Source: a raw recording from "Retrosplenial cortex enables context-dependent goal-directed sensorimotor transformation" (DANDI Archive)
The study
Thirsty head-fixed mice can earn water by licking within 1 s of a 3 ms single-whisker deflection, but only during one of two background noises; licking after a tone is always rewarded. The authors ask how context changes cortical activity flow from sensation to movement.

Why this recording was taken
It is one of many sessions, a control with a calcium-insensitive marker and a local blue laser, probably without ChR2. Awake mouse PB198, left dorsal cortex through the skull, widefield; single cells are not resolved. Marker tdTomato (line inferred): changes reflect blood, movement or stray light, not calcium. One dF/F panel, black -3.6% to white +4.1%, no haemodynamic or motion correction. Anterior right, lateral up, midline along the bottom; the top right corner is outside the brain. Original pixels 27.8 µm, enlarged 2x. 200 frames, 0-19.9 s, five raw frames averaged each; four 5 s trials joined, so the picture jumps every 5 s. Brown noise (whisker rewarded). 1.0 s: whisker deflection, first lick ~1.6 s, water. 6.0, 11.0, 16.0 s: no stimulus, no lick response. Laser for 1 s from each of these times: off the left edge (1.0, 11.0 s), x 16%, y 89% (6.0 s), x 72%, y 74% (16.0 s). Other movements are not listed.

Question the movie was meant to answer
What brightness changes, if any, appear without a calcium indicator around stimulus, licking and laser, and where?

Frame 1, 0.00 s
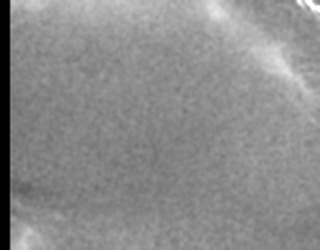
The left dorsal cortex of an awake, thirsty mouse is seen here through the skull, from posterior visual and retrosplenial areas forward to motor cortex, with whisker somatosensory cortex toward the lateral side. In a trained mouse, a whisker deflection normally excites barrel cortex within tens of milliseconds, and activity then reaches frontal motor areas that help drive licking. Active neurons and glia also dilate nearby arterioles, so blood volume rises over about a second. Because tdTomato does not sense calcium, spiking cannot change its fluorescence directly. Haemoglobin, however, absorbs its excitation and emission light, so more blood should dim the cortex. The trials ahead therefore test how much blood flow, brain movement and laser light could mimic neural activity around stimulus and licking.

It is now one second before the whisker deflection, and the cortex is near baseline: most of the convexity is an even mid-grey, close to zero dF/F. The departures lie at its margins, with brightening along the anterolateral and lateral borders and a dark patch beside a bright one near the posterior midline. Such edge and paired signals probably reflect slight brain or skull movement, or blood changes in large surface vessels; one frame cannot separate these.

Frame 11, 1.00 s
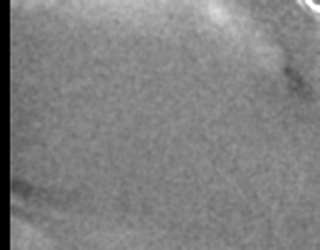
The head or frontal brain probably shifts slightly as the whisker is deflected. In the second before, the cortex is not quite still: the anterolateral border fades, the convexity drifts by a few tenths of a percent, and the posterior midline corner brightens, drops by about 1% at 0.5 s and partly recovers, perhaps with breathing or small postural changes. Then, between 0.9 and 1.0 s, the anterior end of the bright border drops by about 1.5% and turns dark. Blood volume usually takes around half a second or more to respond, so this abrupt change at a high-contrast edge favours movement over the vascular explanation left open earlier. The posterior midline weakens in the same step, but by no more than it did at 0.5 s, so only the frontal change stands out. The first lick is still 0.6 s away, so this could be a whisker or postural reaction to the deflection, or a coincident movement.

Barrel cortex shows no focal signal, only the small fall shared by the whole convexity. That is expected: neurons there may already be firing, but tdTomato cannot report it and their arterioles have had little time to dilate. The laser, aimed beyond the posterior edge, adds no obvious glow.

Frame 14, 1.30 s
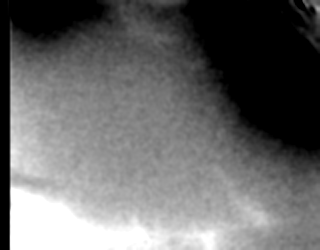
The mouse is probably already making a vigorous face, jaw or body movement that displaces the brain or head; it starts at least 0.5 s before its first detected lick. By 1.1 s, anterolateral frontal cortex dims past the bottom of the scale while posterior midline cortex brightens. The dark area then nearly pauses, and by 1.3 s it expands about threefold as a second one appears posterolaterally and the bright band reaches forward along the midline. Arteriolar dilation is too slow to explain these steps, and added blood should dim tdTomato, not brighten it. Opposite changes at opposite margins instead fit curved cortex shifting or tilting under the camera, although blood displaced from midline veins could contribute. In other work, licking and chewing are among the strongest drivers of brain movement relative to the skull (PMC12119086).

Stray laser light might add to the posterior brightening but cannot darken frontal cortex. Barrel cortex still shows no focal signal. In a calcium recording, this movement could pass for frontal suppression and retrosplenial activation just as sensory activity becomes action.

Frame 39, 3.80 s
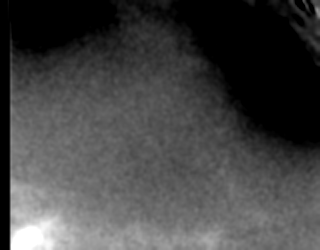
The mouse gets its water at about 1.6 s and probably keeps licking and shifting posture, so movement still dominates. The frontal and posterolateral dark areas merge along the whole lateral border and are largest at 1.5–1.6 s, about a third of the field, just as the first lick is detected. Thin, vessel-like lines near frontal cortex are clearest at 2.1 s, as expected when surface vessels slip out of register. The frontal dark area shrinks sharply by 3.4 s and returns within 0.1 s, too quickly for blood to explain.

The convexity follows these swings. It falls to about 0.5% below baseline at 1.5–1.6 s, rises slightly above it by 1.9 s, and drops to 1.3% below at 3.1 s. It then recovers almost fully by 3.5 s and is 0.9% below at 3.8 s. Most of this is too fast for arterioles, so tilt or focus probably carries it. Its peaks and troughs both drift lower, which leaves room for a small, slower dimming by added blood after licking and arousal. The posterior midline is still bright at 2.1 s, after the laser ended, so stray light was not its main source. The dimming is broad, with no focal barrel-cortex signal.

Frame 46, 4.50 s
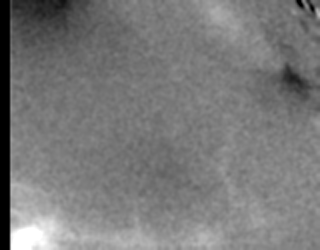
The mouse probably relaxes, or pauses its licking and body movement, so the cortex settles back toward its pre-trial position. The return is halting: the frontal dark area shrinks at 4.0 s, grows again by half at 4.1 s, shrinks over the next 0.3 s, then collapses within 0.1 s to a small remnant at the anterolateral edge, while the adjoining border turns slightly bright again. The posterolateral dark area shrinks too. Blood could not refill and drain frontal cortex that abruptly, so movement remains the best explanation; one more lick or jaw stroke could produce the brief relapse.

The convexity rises from about 0.9% below baseline to near zero over these 0.7 s, pausing when the frontal dark area regrows. That shared timing suggests that tilt or focus contributes much of its recovery. A faint darker patch persists in central-medial cortex, perhaps from residual extra blood. The posterior midline corner stays bright long after the laser ended, so some displacement, or a change in blood in its large veins, probably outlasts the frontal recovery.

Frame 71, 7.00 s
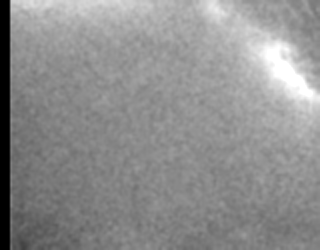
The mouse probably makes small spontaneous head or body movements, even without a whisker stimulus or a detected lick. Near the end of the first trial the frontal edge flickers, bright at 4.6 s, partly dark at 4.7 s and saturated at 4.8 s, while the posterior midline corner stays bright. A new trial begins at 5.0 s, so the corner's switch to dark is a change of trial, not drainage of blood.

Within this trial the frontal edge turns dark at 5.8 s as the posterior corner swings from dark to slightly bright, before any laser light, so movement is the likely cause. The edge then flips to bright at 6.1 s and saturates by 6.2 s, within 0.2 s of laser onset. The mouse could be reacting to the light, and stray light at this edge cannot yet be excluded. The brightness shrinks gradually to 7.0 s. The lit posterior midline cortex shows no glow and is darker at 6.2 s than just before the light. Blue light can dilate arterioles even without ChR2 (PMC5290324), but this corner was at least as dark at 5.0–5.6 s, so its darkness is not evidence for that. The convexity stays within about 1% of baseline, without the broad dimming that accompanied licking.

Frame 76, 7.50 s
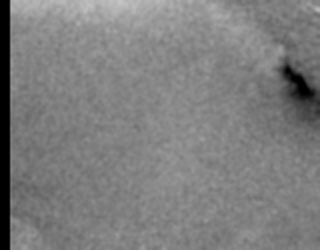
The mouse probably makes another spontaneous movement, small but quick, that shifts the brain or head about half a second after the laser ends. The anterolateral frontal edge stays strongly bright until 7.2 s, fades by 7.4 s, then turns sharply dark within 0.1 s. In that same last step, the dark posterior midline corner becomes slightly bright. This is a weaker version of the pairing around licking in the first trial, frontal dark with posterior bright, so it fits a similar tilt or shift. With no stimulus here, neither whisker input nor reward is needed to produce it.

Because the frontal brightness outlasts the laser, stray light, left open earlier, is unlikely to be its main source. The lit posterior corner dims by about 1% just as the laser ends, by 7.1 s. Loss of scattered light could do this, but no matching rise marked laser onset and the corner made a similar dip at 5.6 s with no light, so ordinary movement or breathing fits as well. Its abrupt reversal at 7.5 s argues against slow recovery from light-evoked dilation. Barrel cortex and most of the convexity stay near baseline, with no broad dimming to suggest added blood.

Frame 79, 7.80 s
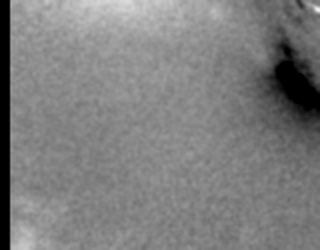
The mouse probably rocks its head or body back and forth, moving the cortex repeatedly; what I called a small, quick movement at 7.5 s now looks like part of a larger, continuing one. Within 0.1 s the anterolateral frontal edge flips from dark to beyond the bright limit as posterior midline cortex darkens. The bright area shrinks by 7.7 s, then the pattern reverses by 7.8 s, leaving the frontal edge darker and the posterior corner bright. That is a frontal swing of more than 7% dF/F, too fast in both directions for vessels to fill and drain.

Medial and posterior convexity also dims mildly at 7.6 s and recovers by 7.8 s, so movement alone can briefly mimic added blood. Licking, chewing or a postural adjustment could drive this: no lick response does not rule out later licks, and 0.1 s averages may blur a faster rhythm. The laser is already off, and barrel cortex shows no focal signal.

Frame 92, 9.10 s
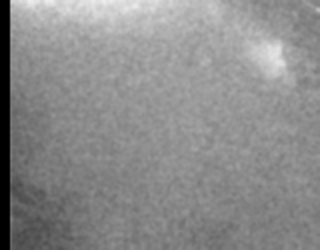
The mouse probably stops rocking by 8.0 s, and the cortex settles into a position like the one held before the bout. The dark frontal edge gives way to modest brightness within 0.2 s, and posterior midline cortex darkens by 8.2 s, restoring the frontal-bright, posterior-dark pairing seen at 7.0 s. No comparable swing follows, but the posterior corner lightens to near zero by 8.5 s and darkens again by 9.0 s. Fluctuations of 1–1.5% on this scale could come from breathing, small postural shifts or pulsing midline veins. The frontal edge brightens until 9.0 s, then drops in one step at 9.1 s.

The posterolateral border also brightens by about 1%, half of it between 8.2 and 8.3 s, and levels off by 8.8 s. Surface vessels could lose some blood at the slower part of this pace, but relaxing posture or focus fits the whole course better.

The convexity rises in parallel, from near baseline at 8.2 s to about 0.8% above it by 8.9 s. The bout therefore leaves no sustained, broad dimming like that around licking, so any vasodilation it evoked was small or masked. The laser site lies in the fluctuating posterior corner, where a delayed vascular response cannot be isolated. Barrel cortex still shows no focal signal.

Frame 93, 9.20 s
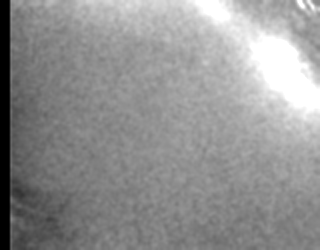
The mouse probably makes another abrupt movement, about 2.2 s after the laser ended and with no whisker stimulus, so neither can be its immediate trigger. Within 0.1 s, anterolateral frontal cortex jumps from modestly bright to beyond the +4.1% limit along most of its border, while the posterolateral border loses about half or more of its brightness. Paired bright and dark lines also sharpen outside the brain. Blood in cortical vessels cannot explain those, so the head, skull or overlying tissue probably moves too, not just the brain within the skull.

The posterolateral brightness that had built up over about half a second is undone in this single step. That weakens the vascular option I left open at 9.1 s and favours a held posture or focus, now broken. Posterior midline cortex stays dark, so this is not a full seesaw like the earlier rocking; the shift may have a different direction. The convexity stays within 1% of baseline, and barrel cortex shows no focal signal.

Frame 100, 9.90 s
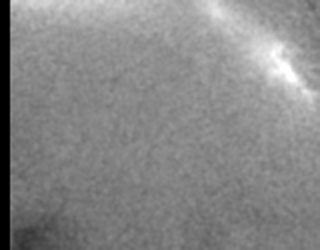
The mouse probably ends this movement within about 0.2 s, and the cortex then eases back toward the position it held before. Anterolateral frontal cortex is still beyond the bright limit at 9.3 s, shrinks to a small bright core by 9.4 s, then fades slowly to 9.9 s. The sharp lines outside the brain vanish in that same fast step, which supports a shift of the head or overlying tissue. The posterior midline moves on a different schedule: at 9.3 s a bright patch appears just lateral to a dark corner and fades by 9.6 s, while the corner is darkest at about 9.7 s and weakens by 9.9 s.

The posterolateral border stays reduced until about 9.6 s and then regains most of its brightness. Its return as the frontal edge settles suggests that it depends on posture or focus, though slow blood changes remain possible.

Medial convexity darkens by about 0.7% at 9.3 s, stays dark until about 9.7 s and largely recovers by 9.9 s. That onset is too abrupt for arteriolar dilation, so movement probably mimics added blood again; a vascular share in the half-second that follows cannot be excluded. Barrel cortex shows no focal signal.

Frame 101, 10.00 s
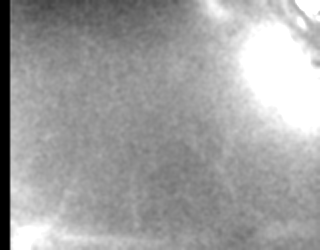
A new trial begins here, so the abrupt change across the cortex is a jump between separate recordings, not something the mouse did within 0.1 s. What matters is the state in which this trial opens: the mouse's head or brain is probably already displaced, or moving, a second before the laser and with no whisker stimulus. Anterolateral frontal cortex is far beyond the bright limit over a broad area, the posterior midline corner is saturated too, and the posterolateral border is dark. Strong bright and dark contours also lie outside the brain, which cortical blood cannot explain, so the head or overlying tissue probably takes part.

Frontal and posterior midline cortex are bright together, unlike the opposite pairing during licking and rocking, so the displacement probably has a different direction or includes a focus change. Thin bright lines in medial cortex may be surface vessels out of register. The convexity sits about 1% above baseline, a broad offset that lower blood volume or focus could give, with no focal barrel-cortex signal. One frame cannot separate a held posture from an ongoing movement.

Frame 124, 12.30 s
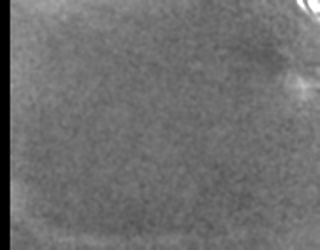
The mouse probably settles from the displaced posture in which this trial opened, so the cortex slides back toward its usual position. Most of the frontal brightness disappears by 10.8 s, before the laser. A narrow strip then fades only slowly until 11.9 s and collapses within 0.2 s, just as the laser ends; by 12.3 s a faint spot remains beside a mildly dark patch. The strip predates the laser, so light is not its main source, although the mouse could be reacting to the light going off. The thin medial lines also vanish, as expected if surface vessels return to register. The posterior midline corner weakens by 10.8 s, rebrightens before the laser and fluctuates while fading, with a sharp dip at 11.9 s, so stray light can be only a minor contributor.

The convexity falls from about 1% above baseline to slightly below it, mostly between 11.0 and 11.4 s, beginning as the laser turns on. Arteriolar dilation is usually slower than this start, so a small postural or focus change, perhaps a reaction to the light, fits better; blood could add to the later part. The dimming is broad, so it gives no clear sign of a local laser effect or barrel-cortex response.

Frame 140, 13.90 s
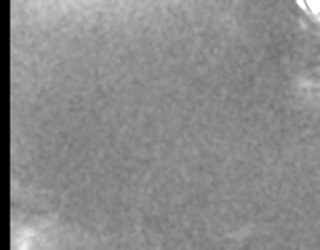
The mouse probably rocks again, without a whisker stimulus and from about 0.4 s after the laser ended, so whisker input cannot be the trigger; a delayed reaction to the light going off is possible. By 12.4–12.5 s anterolateral frontal cortex darkens by about 1% while the posterior midline corner brightens to about 3% beside a dark band, the opposite pairing seen around licking. Frontal cortex then reverses: its edge brightens at 12.6 s, saturates at 12.7–12.8 s, loses most of that brightness by 13.1 s and is faint by 13.9 s. The posterior corner does not reverse with it but stays bright throughout, fluctuating by 1–2%. A frontal swing of about 4% in 0.2 s with little posterior change suggests that the displacement turns from one direction to another, and blood could not follow it that fast.

The convexity rises from slightly below baseline to roughly 0.8% above it by about 13.4 s, then slips back a little. Because this outlasts the frontal flash, absorbing blood may be draining after an earlier dilation; a lasting shift in posture or focus remains possible, especially as the posterolateral border brightens too. The rise is broad, with no focal barrel-cortex signal.

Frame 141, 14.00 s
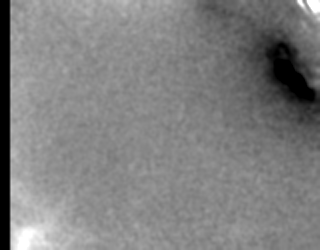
The mouse probably makes another abrupt movement, this time tilting or shifting the brain or head in the direction seen during licking and rocking. Within 0.1 s, anterolateral frontal cortex drops from near baseline, with a faintly bright edge, to below the -3.6% limit, and weaker dimming reaches along the lateral border. The posterior midline corner meanwhile brightens by about 1%, and the posterolateral border loses some of its brightness. This reverses the frontal flash of 12.7 s, so it looks like a new displacement rather than more settling. Blood could not fill frontal vessels so fast, and the laser has been off for 2 s with no whisker stimulus, so neither triggers it directly. An unrewarded late lick is possible.

Most of the convexity stays slightly above baseline away from the frontal margin, so its slow rise survives this step. One step cannot tell whether that rise reflects blood draining or a held focus that this particular movement does not disturb. Barrel cortex shows no focal signal.

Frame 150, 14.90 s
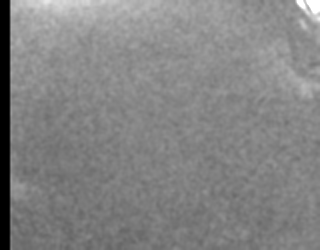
The mouse probably rocks its head or body again, then comes to rest as the trial ends, so what looked like a single abrupt movement at 14.0 s was the start of a short bout. Anterolateral frontal cortex is still dark at 14.1 s, loses nearly all its darkness by 14.2 s, passes through near baseline at 14.3 s, saturates bright by 14.4 s and is faint again by 14.8 s. The posterior midline is darkest at 14.2–14.3 s, before the frontal flash peaks, and turns faintly bright at 14.6 s. This offset suggests that the cortex shifts along more than one direction rather than tilting as a simple seesaw.

The convexity drops from slightly above baseline to about or just below it by 14.3 s, then partly recovers by 14.6 s. That is too fast for blood filling and draining, so posture or focus probably explains much of its earlier elevation as well. The posterolateral border drops below baseline by 14.2 s and then regains its brightness over about half a second, as after earlier movements. Barrel cortex shows no focal signal.

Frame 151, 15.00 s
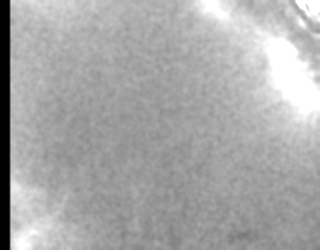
A new trial starts here, so the step from the quiet end of the last one is a jump between recordings, not a movement made within 0.1 s. The mouse probably begins this trial with its head or brain displaced, or moving, a second before the laser and with no whisker stimulus. Anterolateral frontal cortex is far beyond the bright limit, with a second bright patch farther back on the lateral border, and the posterior midline corner is bright too. This frontal-posterior pairing resembles the opening at 10.0 s, but the posterolateral border is mildly bright rather than dark, so the displacement is probably not identical.

Most of the convexity sits about 1% above baseline, as at 10.0 s. Lower blood volume or a shift in focus could cause this; one frame cannot decide. Medial frontal cortex, where the laser will land, shows no bright focus yet, and barrel cortex shows no focal signal.

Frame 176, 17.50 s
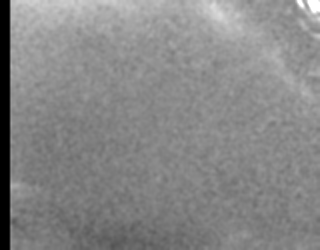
The mouse probably settles from the displaced posture in which this trial opened, but in a jerk rather than a glide. Anterolateral frontal cortex is still saturated along its edge at 15.4 s and weakens at its anterior end at 15.6 s as the posterior midline corner brightens to saturation. Within the next 0.1 s the corner drops by more than 4% and turns dark, and the convexity falls from about 1.3% above baseline to 0.4%. Vessels could not fill that fast, so movement explains most of this dimming. Frontal brightness then shrinks and is almost gone by 16.2 s. All of the reversal precedes the laser.

The convexity is near baseline at 15.8 s, brightens to about 1.2% above by 16.7 s, then falls back by 17.5 s. This slower rise and fall could include changing blood volume, but also fits posture or focus. It starts before the laser and the fall begins near its end, so scattered light may contribute. However, medial frontal cortex gains only about 0.1% over its surroundings during the laser, and brightening is strongest at the distant posterolateral border.

A dark strip persists beside the posterior midline, perhaps from blood in large veins or a held shift. Barrel cortex shows no focal signal.

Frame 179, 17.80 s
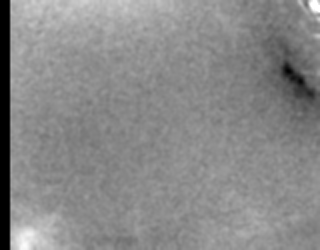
The mouse probably makes another small, quick movement, tilting or shifting the cortex in the direction seen around licking and rocking. Anterolateral frontal cortex loses its faint bright edge by 17.6 s, shows only a thin dark line at 17.7 s, then reaches the dark limit along that edge within 0.1 s as the posterior midline corner lights up. Frontal vessels could not fill that fast. With no whisker stimulus and the laser off since 17.0 s, neither triggers it directly, and similar shifts came about 0.5 s and 2 s after earlier pulses, so no fixed delay links them to the light.

The dark strip beside the posterior midline nearly disappears in the same step, which favours a held shift over the blood in large veins I left open at 17.5 s. Medial frontal cortex brightens faintly near the laser site, but too late for stray light, so displacement probably contributes. The convexity otherwise stays near baseline, with no focal barrel-cortex signal.

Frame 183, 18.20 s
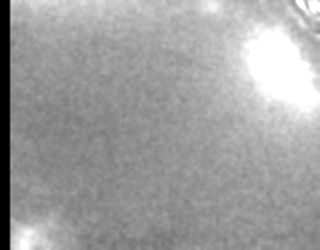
The mouse probably goes on to rock its head or body vigorously, so the small movement I described at 17.8 s was the start of a larger bout. Anterolateral frontal cortex flips from dark to modestly bright within 0.1 s, saturates by 18.0 s, and by 18.2 s is beyond the bright limit over a much wider area. Vessels cannot empty that fast, and sharper contours outside the brain suggest that the head or overlying tissue moves too.

The displacement seems to alternate. A dark patch at the anterior end of the frontal border is present at 17.9 and 18.1 s but absent at 18.0 and 18.2 s, when a bright spot appears on the lateral border. Rhythmic licking or chewing could do this, but two cycles sampled every 0.1 s cannot establish a rate.

The posterior midline corner weakens at 18.0 s beside a new dark band, then rebrightens. Posterior convexity dims and recovers in step, again imitating added blood. Barrel cortex shows no focal signal.

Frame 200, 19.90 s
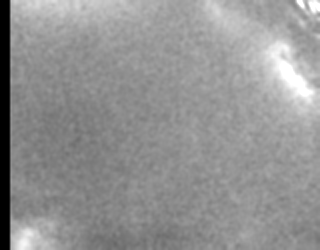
The mouse probably stops rocking after 18.2 s and settles, but not fully: saturated anterolateral frontal cortex shrinks steadily until about 19.3 s, then holds almost unchanged as a narrow strip to the end. No further reversal appears, although brief ones could fall between the frames here. Posterior midline cortex stays bright throughout, so a residual displacement probably persists.

The convexity brightens by roughly half a percent by 18.5–18.8 s and returns by 19.3 s, leaving posterior-medial cortex slightly darker. Arterioles could have dilated after the bout, adding absorbing blood, but the fall accompanies the frontal settling, so posture or focus fits too. The laser went off at 17.0 s, so stray light cannot explain it.

Across these four trials, the largest signals lie at frontal and posterior margins, with or without whisker stimulus and detected licking. Barrel cortex shows no focal signal and the lit sites no clear glow, so movement is probably the main contaminant, with blood a smaller, unresolved one.

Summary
In a calcium recording, whisker input would appear as barrel-cortex activity spreading toward frontal motor areas. Here tdTomato cannot report spiking, so it reveals what else changes cortical brightness. As the whisker is deflected at 1.0 s, the frontal edge starts to dim, and by 1.1 s it is beyond the dark limit while posterior midline cortex brightens. The dark area spreads along the lateral border to about a third of the field by 1.5 s, just before the first detected lick at about 1.6 s. The convexity then swings between slightly above and 1.3% below baseline, in step with the margins; frontal cortex and convexity largely recover by 4.5 s. The mouse probably licks and shifts posture, displacing the brain or head.

Similar signals occur without stimulus or detected lick response: rapid reversals at 7.5–7.8 s, a jump at 9.2 s, a dark-to-bright reversal at 12.4–12.8 s, an abrupt posterior drop at 15.7 s, and bouts at 14.0–14.8 and 17.8–18.2 s. The trials beginning at 10.0 and 15.0 s open already displaced. Slower brightness changes may include blood volume, but often accompany settling.

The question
Partly answered. Substantial changes appear without a calcium indicator, mainly in anterolateral frontal cortex and at the posterior midline, often exceeding the display limits. Around stimulus and licking (1.0–3.8 s), frontal dimming, posterior brightening and fluctuating broad dimming appear. Without either, frontal cortex still swings by more than 7% within 0.1 s (7.5–7.6 s), so movement is the best explanation. Barrel cortex changes by no more than about 0.1% relative to its surroundings in the first half-second, whereas a calcium recording of this dataset shows up to about 1% there in the first 0.1 s. The sites lit at 6.0–7.0 and 16.0–17.0 s gain at most 0.1–0.2%, against 1–3% laser spots in that calcium recording, so weak scattered light is not excluded. An earlier study likewise found no clear whisker response in tdTomato mice, but some positive midline and frontal signals (PMC8285666). One stimulus trial, which also had laser, and no movement record cannot separate stimulus, licking, laser and blood.

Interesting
1. Frontal and posterior cortex change oppositely around licking and at 7.5–7.8 s, but are bright together at 10.0 and 15.0 s, and at 12.4–12.8 s the frontal edge reverses while the posterior corner stays bright. Different actions may displace the brain differently. The patterns are clear; their causes are uncertain. Face and body video with image registration could match each pattern to an action.

2. Strong frontal dimming begins about 0.5 s before the first detected lick. In two control sessions of another mouse, it also precedes the first lick by 0.3–0.7 s in five of five trials, one after a tone, and it is absent from three whisker trials without licking across both mice. Jaw or tongue movement before licking, reported in hits but not misses in a delayed whisker task (PMC8285666), may therefore imitate frontal suppression. Confidence is moderate, because movement was not recorded. High-speed video or jaw muscle recording could test this.

3. Under its fast swings the convexity drifts slightly lower after licking begins (1.9–3.8 s), and it rises by roughly 0.5–1% over a second or so at 12.3–13.4 and 15.8–16.7 s. Arousal-linked vessel changes or slow postural settling could contribute. Confidence in a vascular part is low. Simultaneous green reflectance imaging, pupil tracking and motion correction could separate them.

